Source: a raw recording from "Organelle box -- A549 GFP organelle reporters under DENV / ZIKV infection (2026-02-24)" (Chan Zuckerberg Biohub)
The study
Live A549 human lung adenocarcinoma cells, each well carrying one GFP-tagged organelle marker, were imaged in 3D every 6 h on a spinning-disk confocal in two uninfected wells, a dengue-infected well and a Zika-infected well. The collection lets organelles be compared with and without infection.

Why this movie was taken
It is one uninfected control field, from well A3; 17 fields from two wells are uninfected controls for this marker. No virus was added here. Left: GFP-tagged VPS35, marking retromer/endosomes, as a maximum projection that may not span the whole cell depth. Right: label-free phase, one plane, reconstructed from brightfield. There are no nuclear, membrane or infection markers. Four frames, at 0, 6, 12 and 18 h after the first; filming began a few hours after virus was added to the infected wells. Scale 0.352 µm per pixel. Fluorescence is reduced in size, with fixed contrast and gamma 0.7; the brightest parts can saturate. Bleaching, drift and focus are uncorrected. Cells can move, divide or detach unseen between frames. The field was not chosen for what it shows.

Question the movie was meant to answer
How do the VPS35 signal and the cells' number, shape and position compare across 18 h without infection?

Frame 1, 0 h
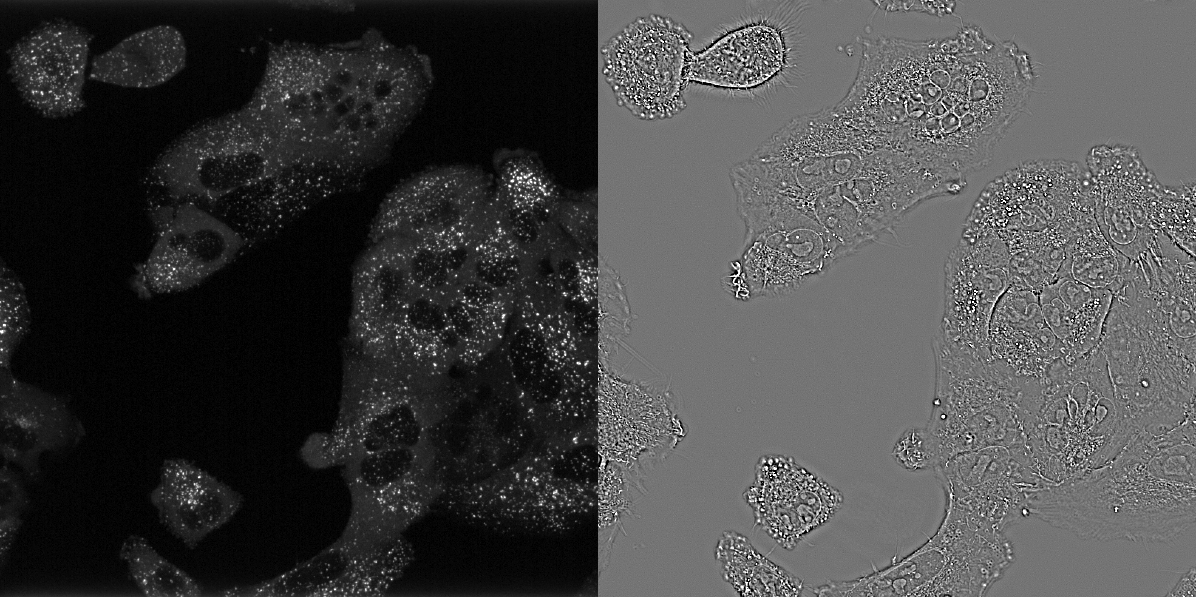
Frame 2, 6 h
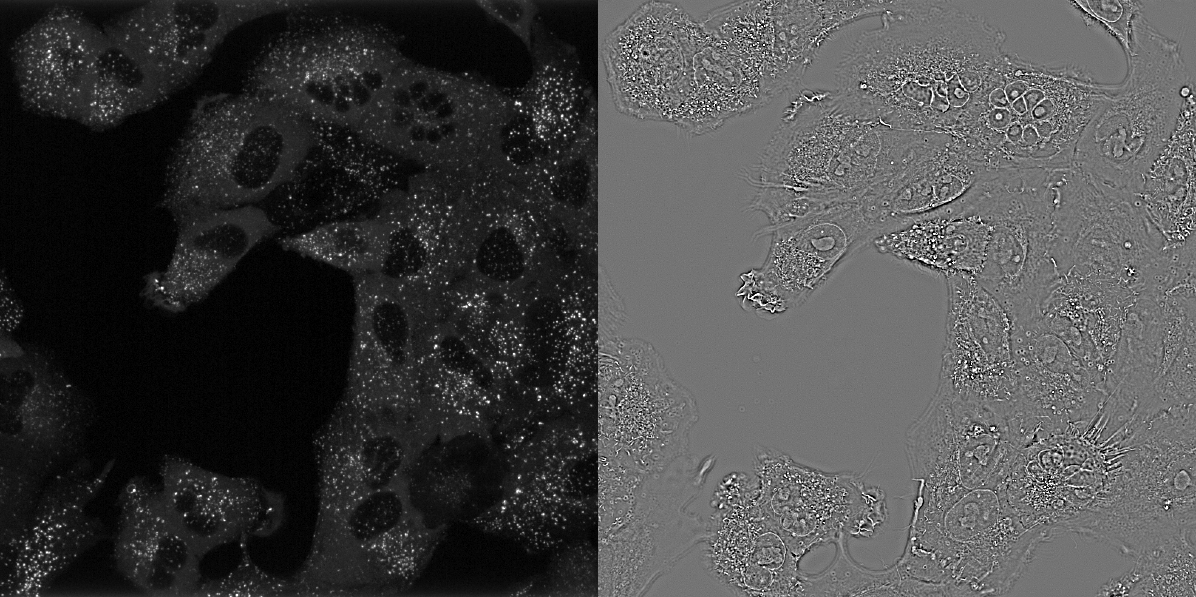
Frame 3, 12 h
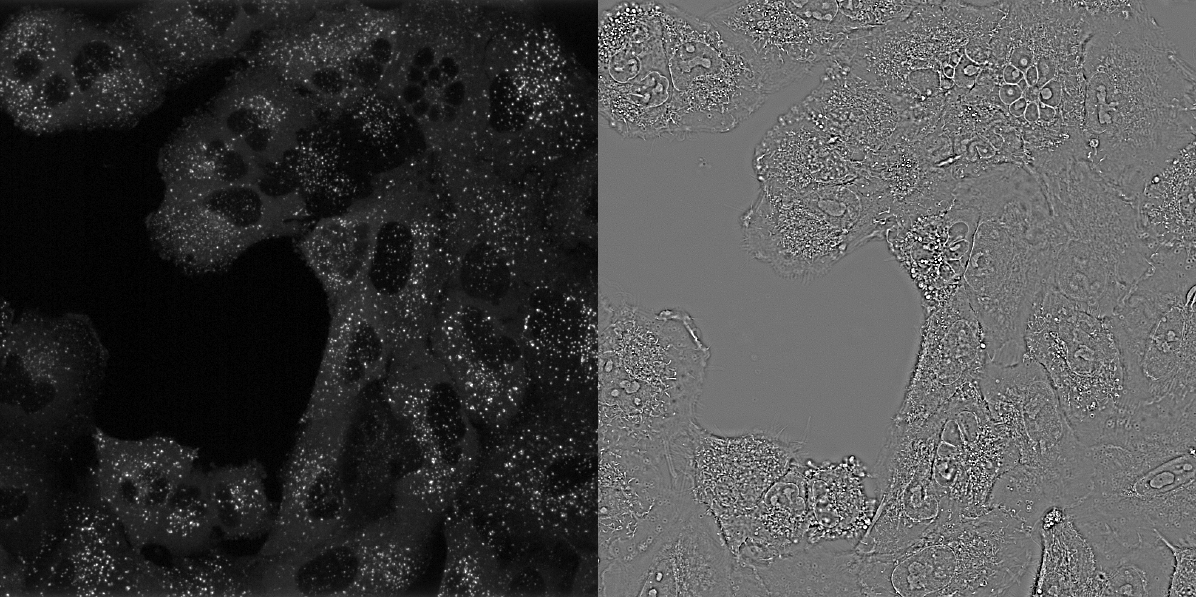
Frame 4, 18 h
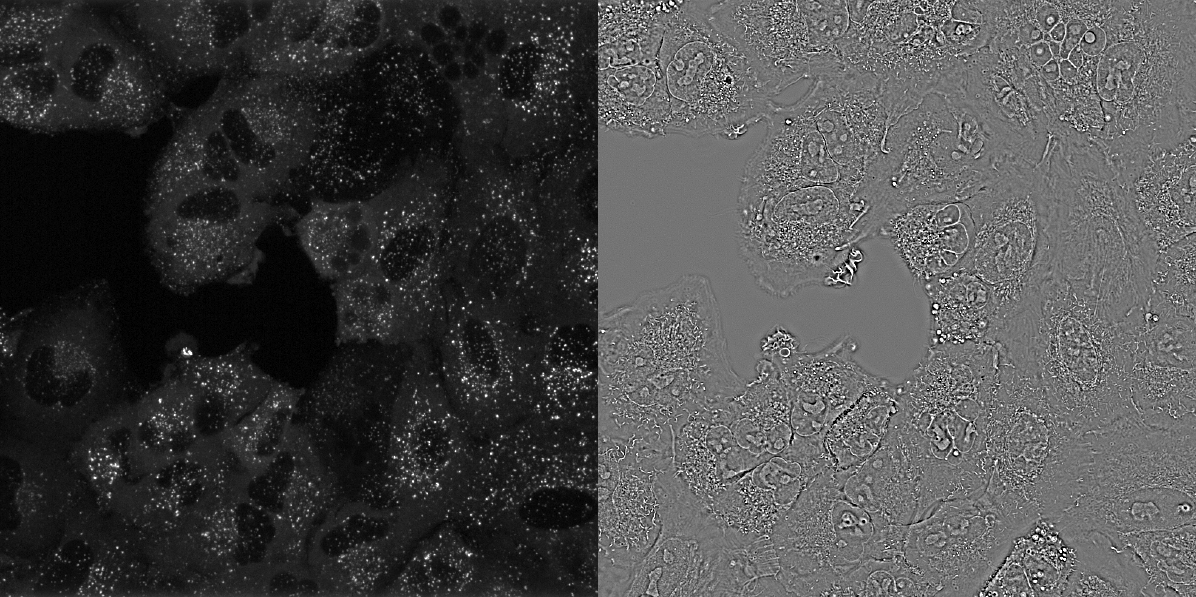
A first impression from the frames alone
A low-haze cell keeps many retromer puncta, suggesting that membrane-bound and cytosolic VPS35 do not scale together. Frames: this cell's cytosolic haze is far weaker than its neighbours', yet sharp puncta are numerous. The earlier measurements put its haze at about a fifth of its neighbours', with comparable puncta density and about twice the share of signal in puncta. Inference: endosomal retromer sites may fill first and the excess tagged VPS35 stay cytosolic, so puncta would be buffered against expression level. A very thin cell would also lose haze more than puncta in a projection, so thickness is the main rival explanation.

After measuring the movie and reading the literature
One dim cell still has bright endosome spots
In a flattened image, one human lung cell had about a quarter of its neighbours' diffuse retromer glow but most of their bright endosome spots, while a second dim cell in the same view had few, so this is one odd and possibly just flat cell, not a general rule.

Retromer sits on endosomes as bright dots, and the unbound pool gives a diffuse haze. The first reader saw a cell with weak haze but plentiful dots and proposed that endosomal sites fill first, with surplus VPS35 left in the cytosol. The test this needs, haze per unit volume, cannot be run on these projections, and the count available does not favour a rule: of two low-haze cells outlined, one keeps its dots and one does not.

The description itself holds in four of four frames. With the display gamma undone, the cell's haze is 22-25% of its neighbours', dot density 78-85% and dot brightness 78-100% at the main threshold. Neighbour pixels were selected for haze, which exaggerates the gap. Summed dot signal is also lower, 64-88%, but less so than haze. Dot width is the same. The cell is present from 0 h; identity between frames is inferred, and frame 3 may contain two cells.

The second dim cell, granular and multi-nucleated, has haze of 18-22 but only 0.5-2.4 bright dots per 1000 pixels. Across 1420 overlapping windows in four control movies, dot density rises with haze, though thickness could produce that. Dot brightness rises only weakly, which is compatible with some buffering. No equivalent whole cell was seen in five other movies.

The projection could have produced the finding. A maximum projection of a layer thinner than the optical section loses diffuse light while a point-like endosome keeps its peak. The cell looks smooth and spread, some of its borders are gradual, and some thin margins at similar haze hold as many dots (17% of 427 overlapping windows). Several measurements go against thinness alone: typical margins hold far fewer and dimmer dots, haze stays low through the cell interior, and it fell only 18% while the outline grew 2.6-fold. A lower concentration of tagged VPS35 may contribute. Autofluorescent lysosomes in a poorly tagged cell and an overlapping neighbour are not excluded.

No paper accompanies the dataset. The nearest paper opened places VPS35-GFP on endosomes and describes RAB7 and SNX3 binding; the passages read do not relate bound to free pool. Saturable sites with spill-over are known for Sec12-Sec16. What is left as new is a single cell.

Conclusion: a real image feature of one cell, cause untested. Flatness, perhaps with lower VPS35, is the likeliest reading. The 3D stacks and an untagged control would decide.

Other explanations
1. Sites fill first and the excess stays cytosolic, as a general rule: ~10%. Against: 1 of the 2 low-haze cells outlined breaks it. The second (granular, multi-nucleated, near x 475, y 440, frames 1-2, haze 18-22) has 2.4 and 0.5 puncta/1000 px at threshold 60, and 10% and 5% of signal in puncta. In 1420 overlapping control windows density rises with haze (slope 1.0, rho 0.56); thickness could drive this. For: amplitude rises only weakly (slope 0.34).
2. Low tagged VPS35 with a high bound fraction in this cell (more Rab7/SNX3 sites or cargo): ~25%. For: low interior haze and little loss on spreading. Against: no volume or adaptor channel; some borders gradual.
3. Little or no VPS35-GFP, puncta being autofluorescent lysosomes: ~12%. Against: width and brightness resemble neighbours; puncta match phase granules no better than shifted controls, within 2 SD (largest 1.9 SD, frame 4), a weak test. In frame 2 haze is lower where phase shows nucleoli (3-9) than in cytosol (9-28). Not excluded without untagged cells.
4. Puncta of a cell lying over or under it: ~7%. They fill and cluster within its outline, but a projection cannot separate layers.
5. Display or detection artefact: ~1%. It survives gamma inversion and three thresholds.

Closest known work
Nearest opened: PMC7420817 (keyword passages). VPS35-GFP-FRB in VPS35-knockout HeLa localises to EEA1 endosomes; retromer binds through SNX3 and RAB7-GTP. Same protein and puncta. What is left as new is only one cell with low haze and kept puncta; the passages read did not relate bound to free pool.
- PMC3275590 (opened by keyword): PpSec12 saturates its Sec16 partner at tER sites and excess spreads into general ER. Same saturable-site logic; different protein, organelle and organism.
- PMC9064294 (opened by keyword): yeast Ede1, cytosolic level buffered and excess in condensates. Same kind of question, opposite partition.
- PMC4110399 (opened): searched words (FRAP, photobleach, cytosol, expression level) not found.
- PMC5105194, PMC6031384 (abstracts only): Rab7/SNX3 recruitment and TBC1D5 control, which make variable recruitment plausible.

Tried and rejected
- Phase-granule coincidence: dim cell within 2 SD of shifted controls in all frames; neighbours in frame 1 were 2.5 SD below (puncta on darker phase). Weak, because phase is one plane and GFP a projection.
- Automatic dim patches mix nuclei, margins and cells; used only as a lead.
- Small tiles touching the dim cell include neighbour cytosol, so outlines were used.
- Extrapolating the window fit gave density z 3.3-3.8, but only 10 of 1420 windows have haze <20, and smaller windows reach 12/1000, so it is not relied on.
- A uniformly sharp cell border, first claimed, was withdrawn after re-reading the profiles.
- One script returned nothing and was rerun.

